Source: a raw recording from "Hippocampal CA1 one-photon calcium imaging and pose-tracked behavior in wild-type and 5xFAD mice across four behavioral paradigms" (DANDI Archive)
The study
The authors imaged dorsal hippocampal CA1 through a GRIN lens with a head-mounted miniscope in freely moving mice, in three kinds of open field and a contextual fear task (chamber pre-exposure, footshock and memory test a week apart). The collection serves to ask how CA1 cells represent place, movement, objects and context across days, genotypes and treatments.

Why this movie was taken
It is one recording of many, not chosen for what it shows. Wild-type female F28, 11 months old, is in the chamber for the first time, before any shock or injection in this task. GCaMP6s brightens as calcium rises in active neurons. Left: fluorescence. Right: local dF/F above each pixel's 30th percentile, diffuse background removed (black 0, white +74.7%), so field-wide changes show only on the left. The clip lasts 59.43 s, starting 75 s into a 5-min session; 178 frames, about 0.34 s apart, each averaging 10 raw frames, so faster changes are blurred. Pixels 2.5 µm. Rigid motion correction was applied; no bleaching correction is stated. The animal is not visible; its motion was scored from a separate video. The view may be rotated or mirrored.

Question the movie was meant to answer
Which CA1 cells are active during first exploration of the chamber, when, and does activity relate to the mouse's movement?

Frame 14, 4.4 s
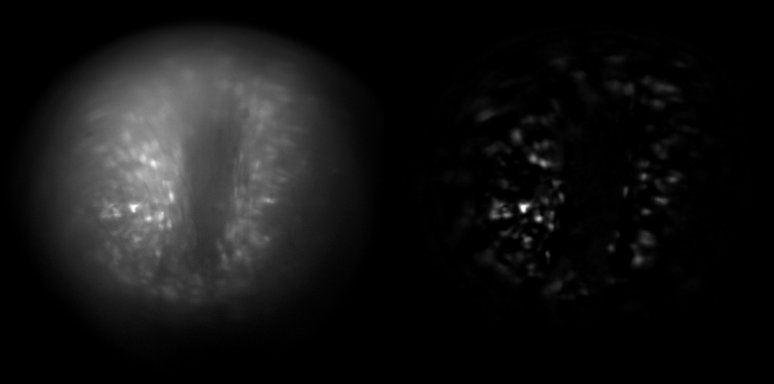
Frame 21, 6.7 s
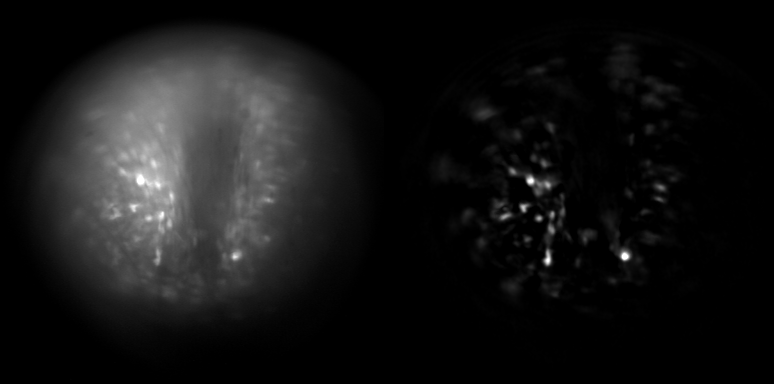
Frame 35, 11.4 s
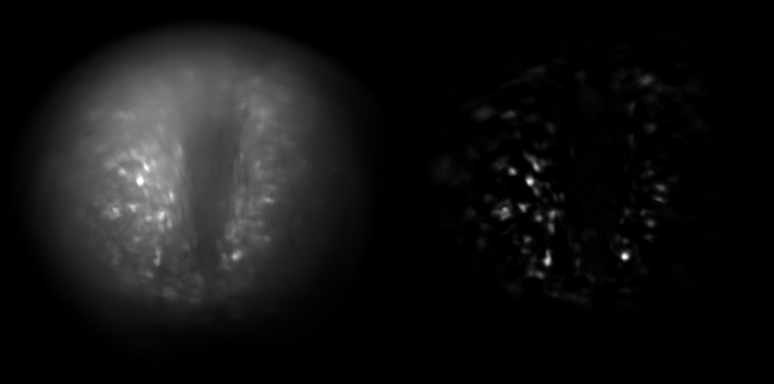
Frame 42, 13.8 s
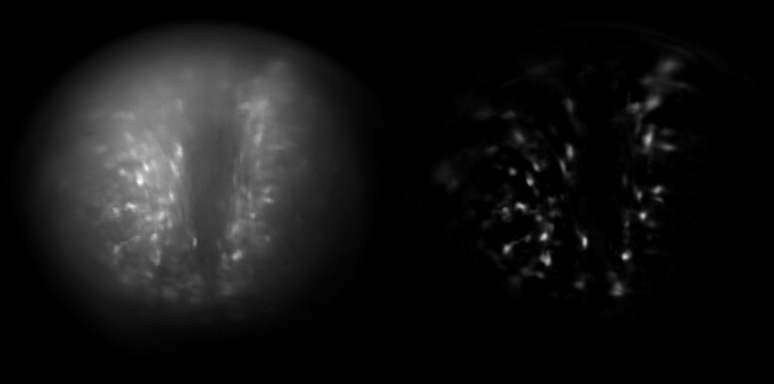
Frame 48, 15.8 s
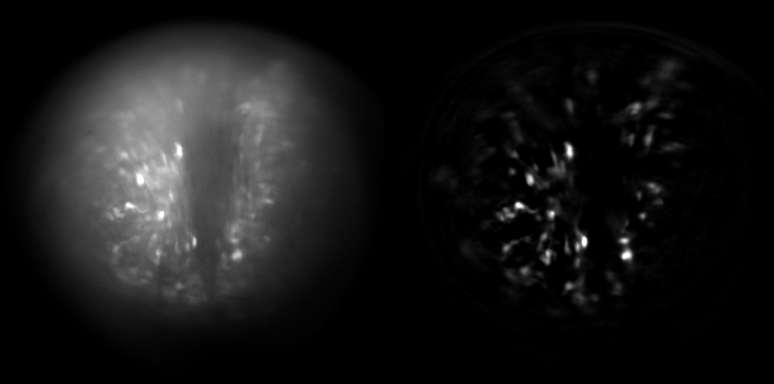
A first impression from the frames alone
Most leading CA1 cells are replaced, often by near neighbours, across the clip's most vigorous movement. Seen: the leaders of about 6-35 s (the compact cell across the band, the trailing-process cell, the 25 s band-edge cell and the pair low in the cluster) are mostly dim after about 38 s. Different foci lead afterwards: the low soma, a compact cell beside the old one, a band-edge cell farther down and the band-edge pair. Several replacements sit only about one to three cell diameters from the cell they replace. Some later leaders were already faintly visible at 25-28 s, including the small neighbour of the compact cell. A few early cells return in place, such as the 15 s band-edge cell at 52.4 s and a slender upper-cluster cell at 54 s. The replacements are displaced in different directions, which argues against a simple lateral shift. The change spans the highest motion score (858 at 36-38 s). Inference: she may have moved to another part of the chamber, or the network may have changed state. A small change of focal depth during hard movement is the main alternative. The earlier notes describe each handover but not this single division.

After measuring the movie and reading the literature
Bright hippocampal cells take turns, no proven switch
In one mouse's clip none of the 15 brightest hippocampal spots of the first part is among the 15 brightest of the second, but random reassignment of the same activity gives this about one time in four, so a single switch at the mouse's most vigorous movement is not shown.

What fails comes first. A single switch of CA1 cells at the mouse's most vigorous movement is not established. When every event keeps its time and size but is given to a random cell, none of the 15 leaders is shared in 23% of runs, and the boundary at 37.6 s has p=0.08. With each cell's number of events kept, 65 of 154 ROIs are active on both sides of 36 s against 73.6 expected (p=0.04), but a stricter event threshold gives 42 against 43.7 (p=0.39), and scanning all splits leaves corrected p of 0.12 and 0.89.

What is seen is real. In this clip 0 of 15 early leaders are among the 15 late ones, and population similarity steps at about 36-38 s in both panels. The step survives removal of the 30 brightest ROIs. But the early leaders had been fading since about 20 s, and of the late leaders five rose at 36-41 s, seven in a burst at 46 s and three after 54 s. Steps of similar size lie at 15.8 and 45.7 s. I favour successive sparse activity, gathered into bursts and stretched by a slow indicator. All tests lean towards separation, so a weak change of ensemble remains possible.

The cause is untested, because position is not supplied. Turnover does not follow movement in this clip (rho -0.03), though it leans that way in all five other movies and reaches p=0.01 in one. A focus change is unlikely but not excluded: shifts are a fraction of a pixel and baseline texture is as alike across 36 s as within the early period, yet sharpness falls slightly, by about as much as a 0.5 px blur would give, and texture changes more across the motion peak than in a control interval.

Nine of 15 late leaders lie within 37.5 um of an early one, but the excess is not secure against the 60 brightest ROIs (p=0.08), and overlap between neighbours was not demixed.

Selecting spots from a maximum projection may itself exaggerate exclusive halves, and a 59 s excerpt cannot show whether the early cells return on revisits. In the other movies, zero of 15 leaders are shared at 30-36 s splits in one of five, one to six in three, nine to eleven in one.

The record does not report the event and no source paper was found. The nearest opened work, PMC10842170, already describes CA1 discharge as unreliable over seconds. Nothing new is established here.

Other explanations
1. The mouse moved to another part of the chamber (weak ensemble block): about 0.1. For: the consistent lean and the visible step. Against: corrected p 0.12 and 0.89, staggered rises. Position needed; cannot be run.
2. State change triggered by vigorous movement: about 0.05. Against: turnover v motion rho -0.03, p=0.89 in this movie; larger-event counts peak at 45-46 s (31), not 36-38 s. For: in the 5 other movies rho is positive (0.26-0.47; p=0.01 in one, 0.08-0.18 in four), and the 36-38 s bin has turnover of 0.81, the bin before 0.95.
3. Focus or sideways shift: about 0.05. Against: in-plane change about 0.14 px whole-field, 0.23 px in the upper right; early/late baseline texture 0.85 v 0.84 within the early period; dark spot persists. For: texture correlation across the motion peak is 0.875 v control 0.974; 46 ROIs step by more than 3 v 29 in control; sharpness falls 0.02120 to 0.02098, about 1.8 SD, similar to the effect of a synthetic 0.5 px blur. So a slight defocus is not excluded. That it would not swap separate cells over several seconds is inference.
4. Neighbour overlap: could help create near-neighbour replacement; traces were not demixed.

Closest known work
PMC10842170 (opened, passages), nearest: CA1 calcium imaging; place-cell discharge is unreliable over seconds, coactivity recurs modestly, and some cells fire mainly when others do not. Same: changing active subsets within seconds. Differs: week-scale remapping design, position known.
PMC8775446 (opened, passages): one-photon CA1 imaging in first exploration of a circular track; its introduction says maps can switch within a session. Differs: position known; no movement-linked boundary in the passages read.
PMC12933062 (opened, passages): no similarity of firing position between neighbouring CA1 place cells; earlier neighbour correlations may reflect bleed-through. Differs: two-photon, position known.
PMC12517686 (abstract only): synchronous CA1 ensembles in novel exploration at ~25 ms; not this timescale.
Left as new: nothing established; only this clip's untested weak block.

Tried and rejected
Rolling each cell independently made the boundary look strong but destroys bursts; replaced by event reassignment and identity shuffles. An earlier shared-cell figure, 62 of 154 v 71 by simple independence (strict 41 v 52), overstated the shortfall because it ignored unequal event numbers; a check replaces it. Near-neighbour p<0.001 weakened to 0.08 with brighter controls. The correlation matrix of low-activity pixels still carried activity. The sharpness test is insensitive below about 0.5 px blur. Projection, averaging and excerpting: ROIs come from a maximum projection over the clip, which selects spots active at least once and favours each spot's single peak, so it can exaggerate exclusive halves; averaging 10 frames with slow GCaMP6s blurs onsets; the clip is 59 of 300 s, so revisits cannot be tested. The right panel's baseline is clip-wide and cannot by itself swap leaders; the step is also in the left panel.

